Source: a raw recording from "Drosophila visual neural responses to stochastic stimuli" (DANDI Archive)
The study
The authors image neurons of the motion-detection circuit in the optic lobe of living fruit flies during visual stimulation. They alter single cell types, mostly through ion channel expression, to ask how the timing of excitatory and inhibitory inputs relates to the speed tuning of the direction-selective T4 (light edges) and T5 (dark edges) cells.

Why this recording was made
It is one of many, from a female fly in which tetanus toxin blocks synaptic output of the amacrine cell CT1, an inhibitory input to T4. Other flies are controls or carry other manipulations. T4 and T5 express GCaMP6f (brighter when calcium rises), imaged by two-photon at 930 nm. Left: fluorescence. Right: change from each pixel's 25th percentile (dF/F), black -33.5%, white +353.1%. The clip is the first 59.69 s (raw frames 1-780 of 12762), 4 raw frames averaged per frame, about 0.31 s each, taking 13 Hz as the rate (a header says 3 Hz). Frames were already motion-corrected, which can leave jumps and black margins; 12 raw frames were moved back. Stripes or uniform flicker are probably stray stimulus light. Scale and the stimulus shown are not recorded; T4 and T5 are not labelled separately.

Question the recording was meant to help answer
How do T4 and T5 respond to visual stimuli when CT1 output is blocked?

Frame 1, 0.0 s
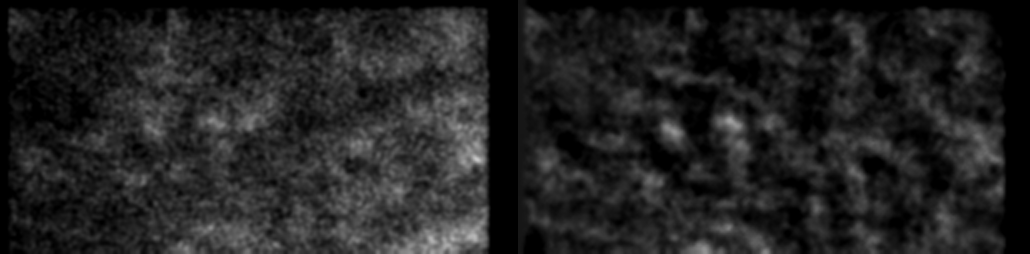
T4 and T5 neurons compute the direction of visual motion in the fly's optic lobe. From other work, T4 dendrites in the medulla and T5 dendrites in the lobula combine excitatory and inhibitory inputs that are offset in space and time, and each subtype sends its axon to one of four direction-specific layers of the lobula plate (PMC5582866). CT1, a single large GABAergic cell per side, contacts both dendritic zones column by column and is the only inhibitory columnar input to T5 dendrites (PMC6338461), so it probably helps suppress responses to non-preferred motion. Here tetanus toxin cleaves synaptobrevin in CT1, blocking its vesicle release, so the recording probes how T4 and T5 respond without that inhibition.

At the start, the T4/T5 population shows no clear activity. GCaMP6f fluorescence is dim and diffuse, as expected of densely packed fine neurites. The mottled dF/F, including two small mid-field patches, comes mostly from tissue sitting out of register in this frame, so it should not be read as raised calcium. The stronger fluorescence along one side has no matching strong dF/F, so it more likely reflects denser or better-focused GCaMP-filled neurites. Nothing here yet shows a visual response or an effect of silencing CT1.

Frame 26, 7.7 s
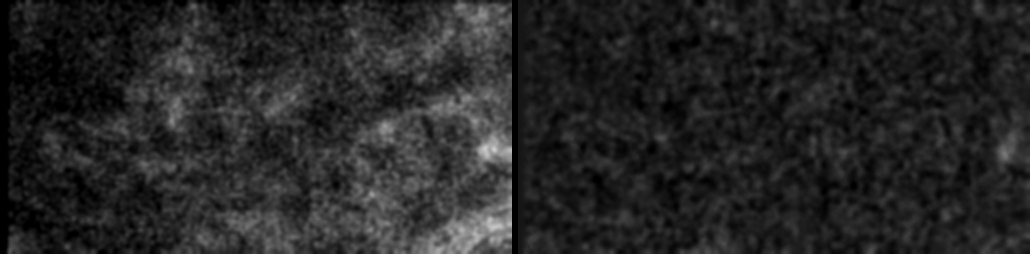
A small group of T4/T5 processes at one edge of the neuropil went through a slow calcium transient while the rest of the population stayed near baseline. GCaMP6f there is already bright by 0.3-0.9 s, stays strong, near a doubling, until about 4.3 s, and falls to roughly half that by 5.2 s. After dipping near 7 s the site rose weakly again, which is the faint dF/F patch at 7.7 s. In other work GCaMP6f signals fall within about a second (PMC5138832), so several seconds of signal with a late second rise suggest sustained or repeated input rather than one brief burst. A local patch could fit retinotopy, with only columns viewing one part of space being driven, but spontaneous activity is equally possible without the stimulus record.

The tissue is displaced in the first second, so the exact onset at this cropped edge is uncertain; after that it holds still while the signal persists, so drift does not explain it. The neighbouring bright band shows much weaker dF/F, in line with mostly resting fluorescence. No effect of CT1 block can be inferred without controls.

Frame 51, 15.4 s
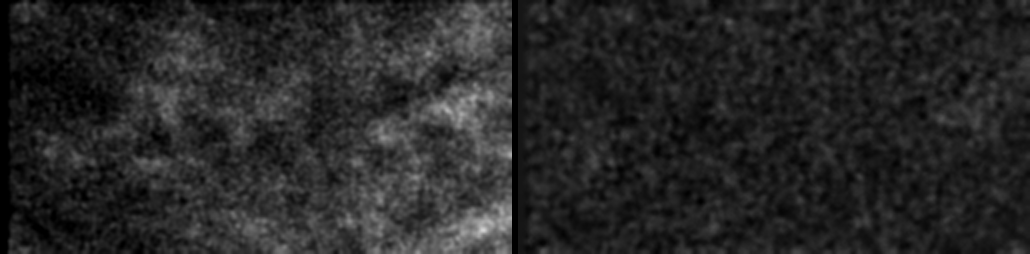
A first ordered sweep of T4/T5 activity crossed almost the whole neuropil, as a moving edge crossing neighbouring retinotopic columns would produce. After a quiet spell around 10.2 s, a compact, bouton-like cluster at one side fired at 11.1 s. Calcium then passed step by step along a single curved strip: a diagonal chain of lobed processes at 11.7 s, the strip's lowest part at 12.0-12.3 s, a compact cluster beyond it at 12.9 s, and weaker signals climbing toward the opposite edge by 13.5-14.2 s. A faint trace remained at 15.4 s. The tissue above this strip stayed nearly silent.

The resting pattern did not shift, so calcium rises explain this, not drift. Each group was bright for well under a second or so, close to GCaMP6f's known decay and unlike the earlier slow transient. The strip is probably axon terminals in one lobula plate layer, recruited by motion in their preferred direction; that identity is a guess. Another CT1-blocked fly and control flies also show strong, ordered activity about 11-14 s into their recordings, so a shared stimulus is much likelier than spontaneous firing. CT1's contribution remains unresolved.

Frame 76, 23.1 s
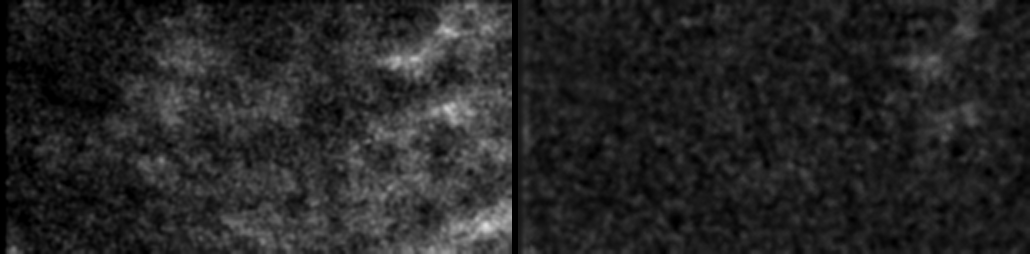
The T4/T5 population returned to rest for more than six seconds, then two neighbouring strips of processes became weakly active. From 16.6 to 21.8 s the dF/F map held no lasting patch, while GCaMP6f fluorescence kept its resting pattern of bands. From 22.2 s the strips flanking a dim gap brightened, and by 23.1 s the upper one had risen by only about 50% and the lower by about 30%, far below the sweep that ended near 14 s. Other bands stayed near baseline and the tissue did not shift, so weak local calcium entry is likely, though a small focus change could contribute.

Background signal in the dimmest tissue stayed higher after that sweep than before it. This is probably stray light from a brighter screen, so the edge that crossed may have been a light one, which T4 would report. That is an inference.

If the strips are axon terminals in adjacent lobula plate layers, two direction subtypes may be responding at once. They could equally be branches within one layer or dendrites sharing input. Joint activity alone therefore does not show that blocking CT1 weakened direction selectivity.

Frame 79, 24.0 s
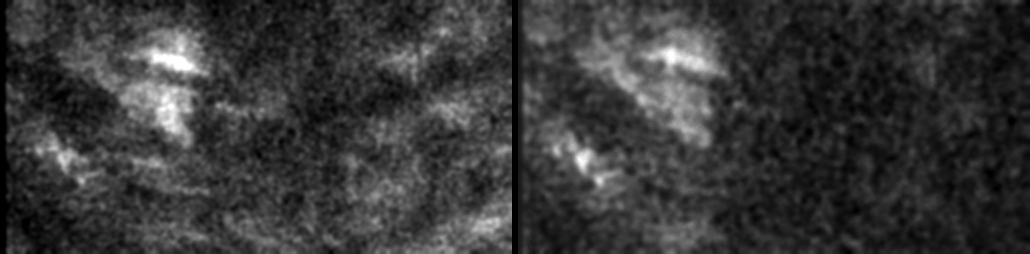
While the two strips stayed weakly active, separate groups of T4/T5 processes on the opposite side of the neuropil fired strongly in quick succession. GCaMP6f signal appeared at 23.4 s in two small patches along the far edge. By 23.7 s one had become a very strong elongated band, on the stretch of tissue where the sweep at 11.1 s began, while a second cluster deeper in the tissue began to brighten. By 24.0 s the band was weaker, with its peak further along its length, and the cluster had spread into a bright bar and a wedge separated by a dim gap. The strips held their small dF/F rise throughout, so activity did not pass from them to the far side.

The resting bands elsewhere stayed in place to within a few percent of the band's length, so staggered calcium entry explains this better than drift. An edge entering the same side of the retinotopic map again would produce such a start. The bar and wedge were silent in the sweep at 11-13.5 s, so this stimulus recruits additional cells, perhaps in another layer or neuropil; that is a guess. Blocking CT1 clearly leaves strong, brief, local transients possible, but whether it altered them needs controls.

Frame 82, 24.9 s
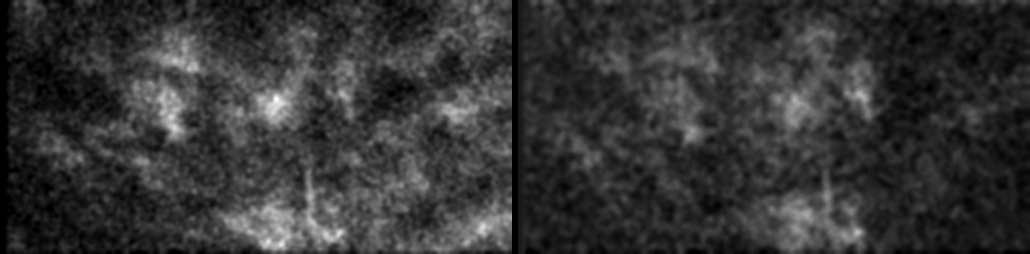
T4/T5 activity swept across the neuropil in the same direction as the sweep at 11-13.5 s, so neighbouring groups of processes were probably recruited one after another. The bar and wedge peaked at 24.3 s as intense, lobed chains near the top of the dF/F range, just as the far-edge band went quiet. By 24.6 s they had dropped to a weak residue, while processes beside them and a separate cluster along the lower edge brightened. By 24.9 s the upper activity had reached still more distant patches, and the lower cluster was fading as a thin neurite running into it became visible.

The lower front retraces the curved strip used in the earlier sweep, whereas the upper front crosses tissue that was nearly silent then. The strip's processes therefore probably share a preferred direction, and the upper processes respond to something that differed between the two stimuli, such as edge polarity. Two roughly parallel fronts moving together fit an edge crossing retinotopic columns represented in two layers or neuropils. Resting bands held position, though the abrupt fall after 24.3 s may include a focus change. Whether blocking CT1 altered response size or selectivity still cannot be judged.

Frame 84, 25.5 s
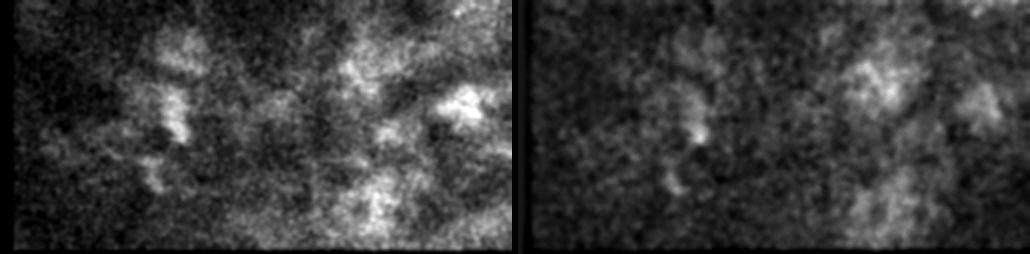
The wave of T4/T5 activity kept travelling the same way, recruiting fresh groups of processes as those behind them fell quiet. Along the lower edge, the thin neurite seen at 24.9 s was joined by a second, roughly parallel one by 25.2 s. By 25.5 s both had faded and a broad cluster had brightened farther along. In the upper tissue, GCaMP6f signal passed from one group to its neighbour, which grew into a wide lobed patch by 25.5 s. The advance is clearly larger than the small tissue shift, and resting bands behind the fronts stayed put, so sequential calcium entry fits best. The paired neurites may belong to neighbouring columns, which would support a retinotopic sweep.

A separate cluster ahead of the upper front also strengthened from 25.2 s, so a single simple front does not explain everything; it may lie in another layer or neuropil. Two small dF/F spots behind the fronts could reflect displacement. CT1's role remains unresolved.

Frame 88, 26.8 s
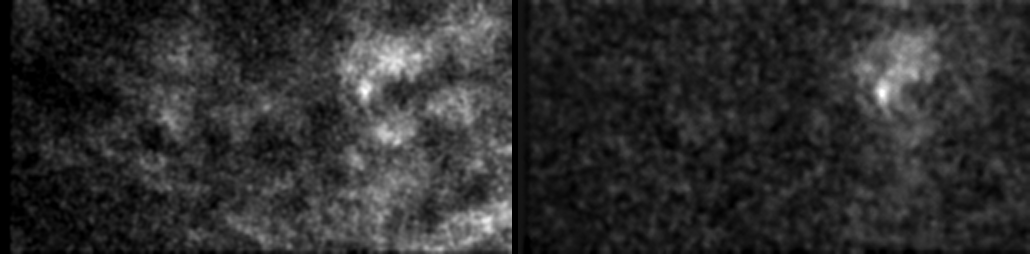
The travelling wave of T4/T5 activity came to a halt and died away, with its last processes in the upper tissue staying active longest. That lobed patch strengthened in place, peaking around 25.8-26.2 s, while the lower cluster, the cluster ahead and the weak patches behind faded by about 26.5 s. No fresh group was strongly recruited, as expected if a moving edge stopped or left the field of view, or a spontaneous wave ran out.

At 26.5 s a thin neurite carried calcium signal through a bright bead and across the dim gap. It is probably an axon with a bouton, though that frame is also sharper. The bead still glowed at 26.8 s, consistent with continued input or slow calcium clearance. Missing CT1 inhibition might prolong such a response, but controls are needed.

The spots behind the fronts, earlier suspected as displacement, decayed gradually in both views, so residual calcium now seems likelier.

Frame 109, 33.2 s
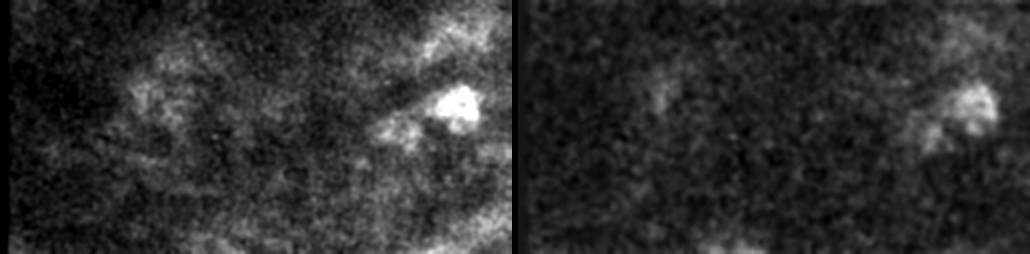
The last T4/T5 processes of the wave stayed active for about five seconds and were driven a second time before returning to rest; the circuit then re-engaged on the other side of the dim gap. The lobed patch and its bead declined until about 28.6 s, brightened again at 29.2-29.8 s, when the bead regained most of its 26.8 s level, and fell to a faint trace by 31.1 s. A second rise points to renewed or persistent local input rather than slow calcium clearance alone. Background signal in the dimmest tissue had fallen back by now, as if the screen had darkened, so these cells may be responding to darkness or to a dark edge; that is a guess. Loss of CT1 inhibition could prolong such activity, but the brief transients elsewhere argue against a general slowing.

At 32.0 s two small groups within the old patch's band brightened moderately. By 33.2 s these had faded, and a compact, lobed cluster across the gap was very bright in both views, with a weaker neighbour, probably axon terminals. Fainter dF/F rose in distant processes and at the lower edge, so several sites were active at once. This new start lies at the side where the previous sweep ended, which could reflect motion in a different direction.

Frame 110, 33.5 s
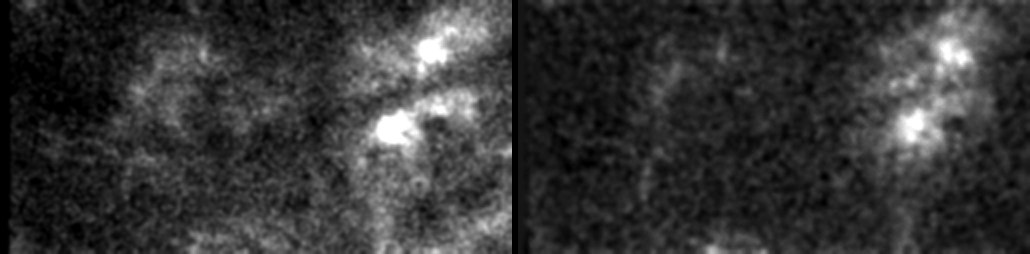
T4/T5 activity moved on within about 0.3 s, leaving one group of processes and strongly recruiting two others on either side of the dim gap. The compact cluster that dominated at 33.2 s fell to a moderate residue, while its weaker neighbour in the same strip became very bright in both views. Across the gap, a group that had shown only faint dF/F rose into a compact, bead-like cluster, probably axon terminals.

The resting bands moved far less than the activity peak, so successive calcium entry fits better than displacement. The first cluster's fall is fast for GCaMP6f, however, so a small focus change may add to it. A moving edge passing between neighbouring columns, driving terminals in two layers together, would explain the pairing; spontaneous activity remains possible. A faint thin neurite running from the lower bright cluster toward the lower edge may be its supplying axon. Co-activation across the gap does not establish lost direction selectivity after CT1 block.

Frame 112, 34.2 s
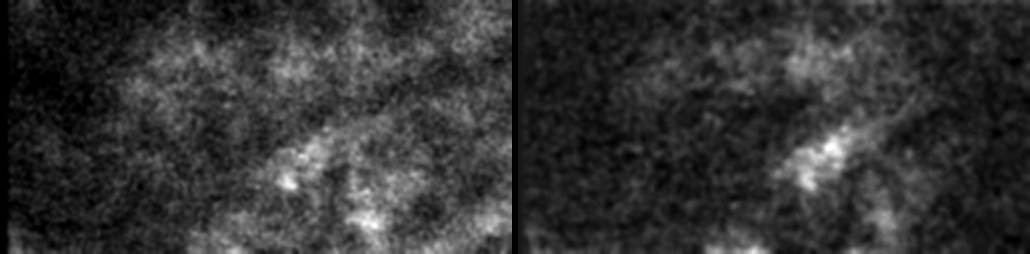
T4/T5 activity swept along both sides of the dim gap in the direction opposite to the sweeps at 11-13.5 s and 23.4-26 s, recruiting new processes as those active at 33.5 s fell quiet. By 33.8 s both bright clusters had dropped sharply and weaker dF/F had spread ahead of them. By 34.2 s a compact, lobed group farther along the lower strip was strongly active, and a broader, moderate patch had risen farther along the upper one. A faint thin process trails back from the lower group, probably a neurite with residual or conducted calcium.

The reversal is what retinotopic columns should show if an edge now moves the other way across the eye. The paired advance suggests that the columns are represented in two layers or neuropils. Control flies show ordered sweeps at the same recording time, also reversed from their earlier ones, so a shared stimulus is much likelier than a spontaneous wave. The abrupt dip at 33.8 s may include a focus change. A patch nearer the lower edge, along the presumed supplying axon, brightened separately by 34.2 s, so it may belong to other cells. Whether CT1 block shaped this spread remains unresolved.

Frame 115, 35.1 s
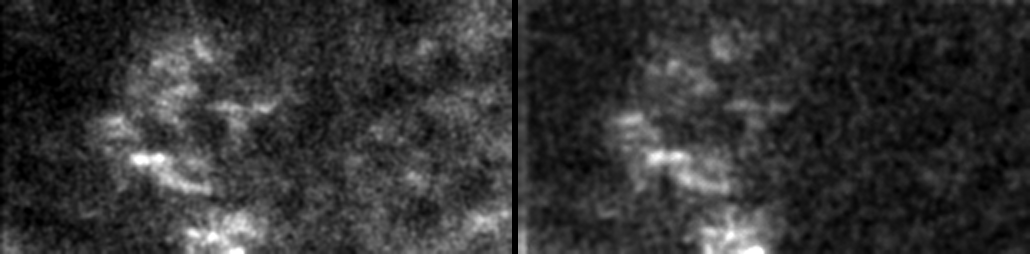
The travelling T4/T5 activity neared the far side of the tissue, where the processes active at 34.2 s fell quiet and new ones took over. In the lower strip, calcium moved to a beaded group at 34.5 s, then by 34.8 s to a very bright swelling with two roughly parallel branches, probably boutons on terminal arbors. By 35.1 s these had weakened and processes just beyond had joined. The upper patch peaked near 34.5 s and faded, and a moderate group farther along followed by 35.1 s, so the upper front seems to lag.

This strip runs beside the one used in the first two sweeps, on its inner side, and overlaps it little. Opposite sweep directions thus engage neighbouring strips, as adjacent lobula plate layers for opposite horizontal directions would (known from other work, PMC5582866). If so, some direction selectivity survives without CT1 release, though the layers are not marked here.

A thin T-shaped neurite between the upper and lower fronts, visible from 34.8 s, is probably a branch point. The cluster at the lower edge rose strongly only at 35.1 s and does lie on the older strip, so the separation is incomplete.

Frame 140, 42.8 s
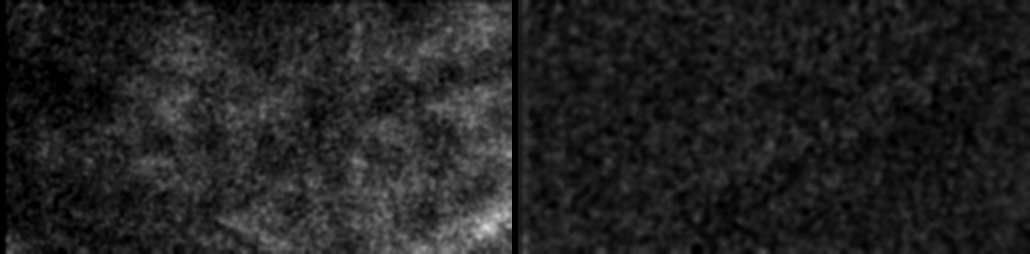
The T4/T5 sweep ran on to the edge of the imaged tissue, and the whole population then returned to rest for at least five seconds. By 35.4 s the bright swelling and its branches had lost most of their signal, and a thin process beyond them, running to the tissue edge, was active through 35.7 s. At 36.0-36.3 s only a compact patch just ahead of the earlier upper group remained strong, with a remnant at the lower edge. This supports the earlier suggestion that the upper front lags the lower one. By 37.5 s all were gone, and through 42.8 s GCaMP6f showed only its resting bands.

Calcium cleared here within about 1-2.5 s, near the indicator's known decay. The long tail after the previous sweep was therefore probably sustained local input, and a general slowing of responses by CT1 block looks less likely. Background signal in the dimmest tissue is again somewhat raised, as after the first sweep, so this edge too may have brightened the screen.

The quiet period shows that silencing CT1 output does not cause constant bursting. It cannot exclude steadily raised calcium, because dF/F is measured against each pixel's own low values.

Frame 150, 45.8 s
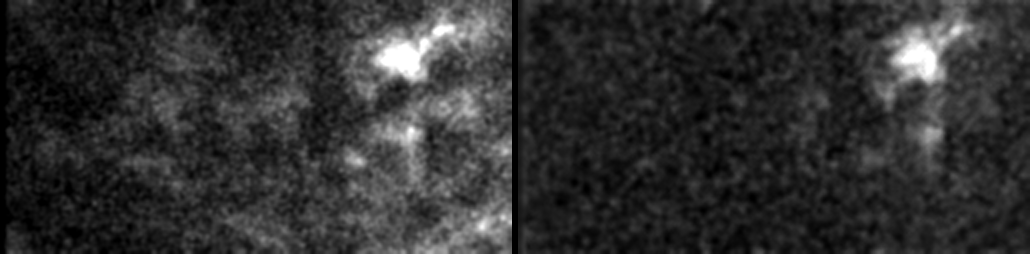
The T4/T5 population stayed at rest until at least 45.2 s, nearly eight seconds in all, then a local group of processes switched on strongly within about 0.6 s. By 45.8 s GCaMP6f in the upper strip had risen near the top of the dF/F range, in a lobed patch with a beaded arm, probably axon terminals. Across the dim gap, a weaker spot with a thin process trailing from it rose together with the patch, perhaps a bouton and its axon. The resting bands stayed in place, so synchronous calcium entry fits better than drift.

Pairing across the gap recurs from earlier bouts, which suggests that matching columns in two layers or neuropils share a drive. The bout starts at the side where the 33 s sweep began. Onsets so far, at about 11.1, 23.4, 32.9 and 45.5 s, are uneven because the start side has changed; bouts starting from the same side are about 12.5 s apart. Such regular timing, shared with control flies, points to a repeated stimulus rather than spontaneous activity. With CT1 output blocked, these cells still give a large, localized response; whether its size or selectivity is altered needs matched controls.

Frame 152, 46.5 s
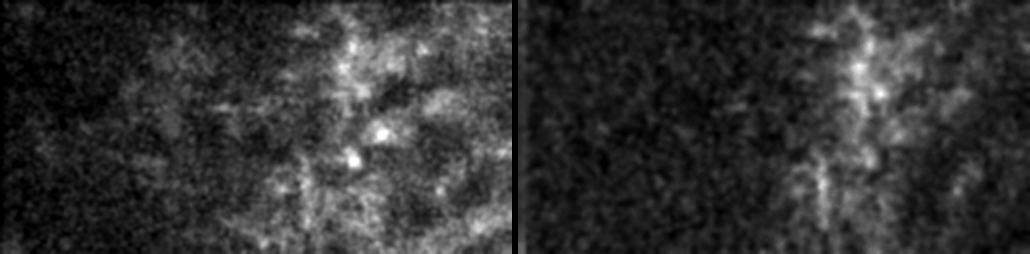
The T4/T5 response at 45.8 s became a travelling one, moving the same way as the 33-36 s sweep, with calcium passing to neighbouring processes as the first group declined. By 46.2 s the strong upper patch had weakened and a pair of beads beside it had switched on. Across the dim gap, the trailing spot gave way to a compact, very bright swelling farther along, probably a bouton. By 46.5 s that swelling had fallen by about 40% but was still clearly active, and a beaded chain of moderate signal had formed ahead of the old patch, with a separate thin neurite active toward the lower edge.

The swelling held its position as it faded, so successive calcium entry explains this better than drift, and its decline over 0.3 s suits GCaMP6f decay once input has moved on. The neurite lies where one was active at 24.9 s, during a sweep in the opposite direction, so it may be a process that responds to both.

Chain and neurite form a rough front across the strips, as an edge crossing one row of columns represented in several layers would probably produce. With CT1 output blocked, activity still advances in order.

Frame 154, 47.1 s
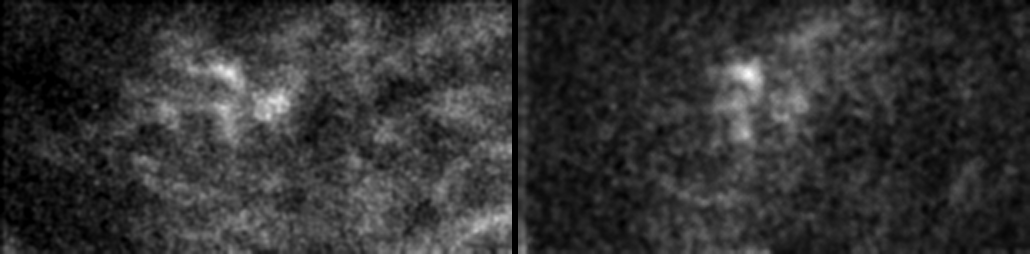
T4/T5 activity kept advancing in the same direction and became concentrated in a few groups of processes well ahead of the earlier front. By 46.8 s the beaded chain had weakened into a broad, moderate patch extending forward, and a compact spot had brightened beyond it. By 47.1 s the chain and patch were nearly at rest, the spot had become a moderate, lobed cluster, and a stronger cluster with a tail of smaller beads, probably boutons, had switched on still farther along. This stepwise handover again fits an edge crossing neighbouring columns.

The thin neurite toward the lower edge lost its signal by 46.8 s, and only a faint arc of dF/F lay ahead of it at 47.1 s, so the two fronts no longer match in strength. The bright swelling of 46.2-46.5 s also returned close to its resting fluorescence by 46.8-47.1 s, clearing within about 0.6 s of its peak. That speed is near GCaMP6f's own decay and gives no sign of prolonged calcium in this process. Texture softened after 46.5 s, so a focus change may exaggerate some losses. CT1's role remains unresolved.

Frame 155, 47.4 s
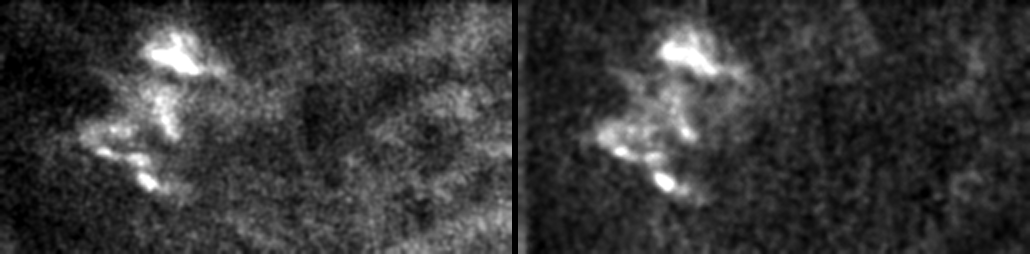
The T4/T5 sweep reached the far end of the strips, where several groups of processes switched on strongly within about 0.3 s while those active at 47.1 s fell close to rest. Ahead of the former cluster, GCaMP6f rose near the top of the dF/F range in a broad, lobed patch, with a beaded bar below it. A chain of bright beads, probably boutons, also lit up toward the lower edge, just beyond the faint arc seen at 47.1 s. The mismatch between fronts noted then was therefore brief.

Patch, bar and chain form a rough curve linking the strips, as at 35.1 s, so the same end of the map was probably driven again, perhaps by a repeated moving edge; a recurring spontaneous wave remains possible. The patch and bar resemble the previous cluster and tail, but resting bands moved much less, favouring recruitment of similar neighbouring arbors over drift. Sharper focus may add to the contrast. CT1's role remains unresolved.

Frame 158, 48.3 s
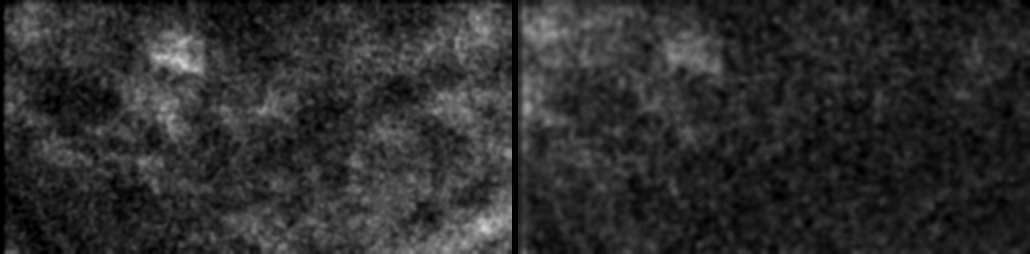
The T4/T5 sweep made its last steps to the far edge of the neuropil, leaving the upper patch behind it as the longest-lasting strong site. By 47.7 s the bar and the bead chain toward the lower edge had weakened, while a diagonal beaded string of processes just beyond the bar had switched on, probably boutons of the next columns. By 48.0 s the string was gone and the patch, still near the top of the dF/F range at 47.7 s, had dropped to moderate; it is weaker again at 48.3 s. An upper patch also outlasted the rest at 36.3 s.

Weak, diffuse dF/F rose at the neuropil's far edge from 47.7 s and was clear at 48.0-48.3 s. The same tissue was among the first to light at 23.4-23.7 s, when a sweep entered from that side, so it is probably the end of the map being driven as the edge left. The dark hollow beside it is a permanently dim area rather than displaced tissue. Most strong signals cleared within about a second, again giving no sign of generally prolonged responses after CT1 block.

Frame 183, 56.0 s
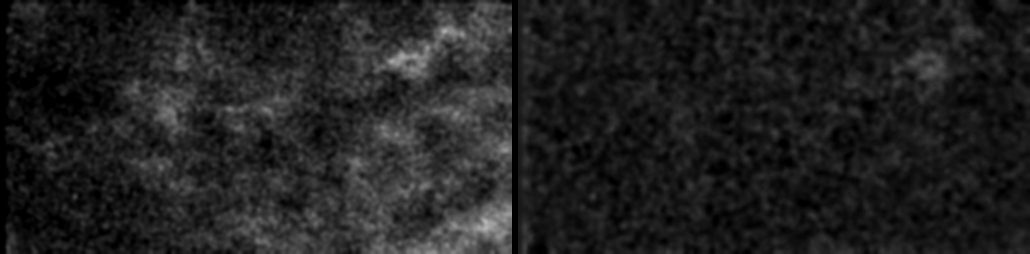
The T4/T5 population faded after the sweep and gave one weak, scattered response, after which a single site stayed active for seconds. The upper patch declined slowly, still about 60-80% above baseline at 49.2-49.5 s, when processes just beside it brightened moderately, ending in a short tail. Diffuse dF/F appeared on the opposite side at the same time. Most of this was gone by 50.8 s, as was the far-edge signal of 48.3 s.

From 49.8 s a lobed, oblique process near the opposite upper edge brightened, peaked near a doubling at 50.2 s, and kept a weaker dF/F of roughly 40-85% through 56.0 s. It matches the shape of the patch that opened the sweep at 45.8 s, and the surrounding texture stayed in place, so sustained or repeated calcium entry into those same terminals is likelier than a new neurite drifting into focus. The dimmest tissue is again at its lowest background, as at 26-31 s, when a patch in this region also stayed active. These cells may therefore respond persistently to a darkened screen; that is a guess. The persistence cannot be credited to CT1 block without matched controls.

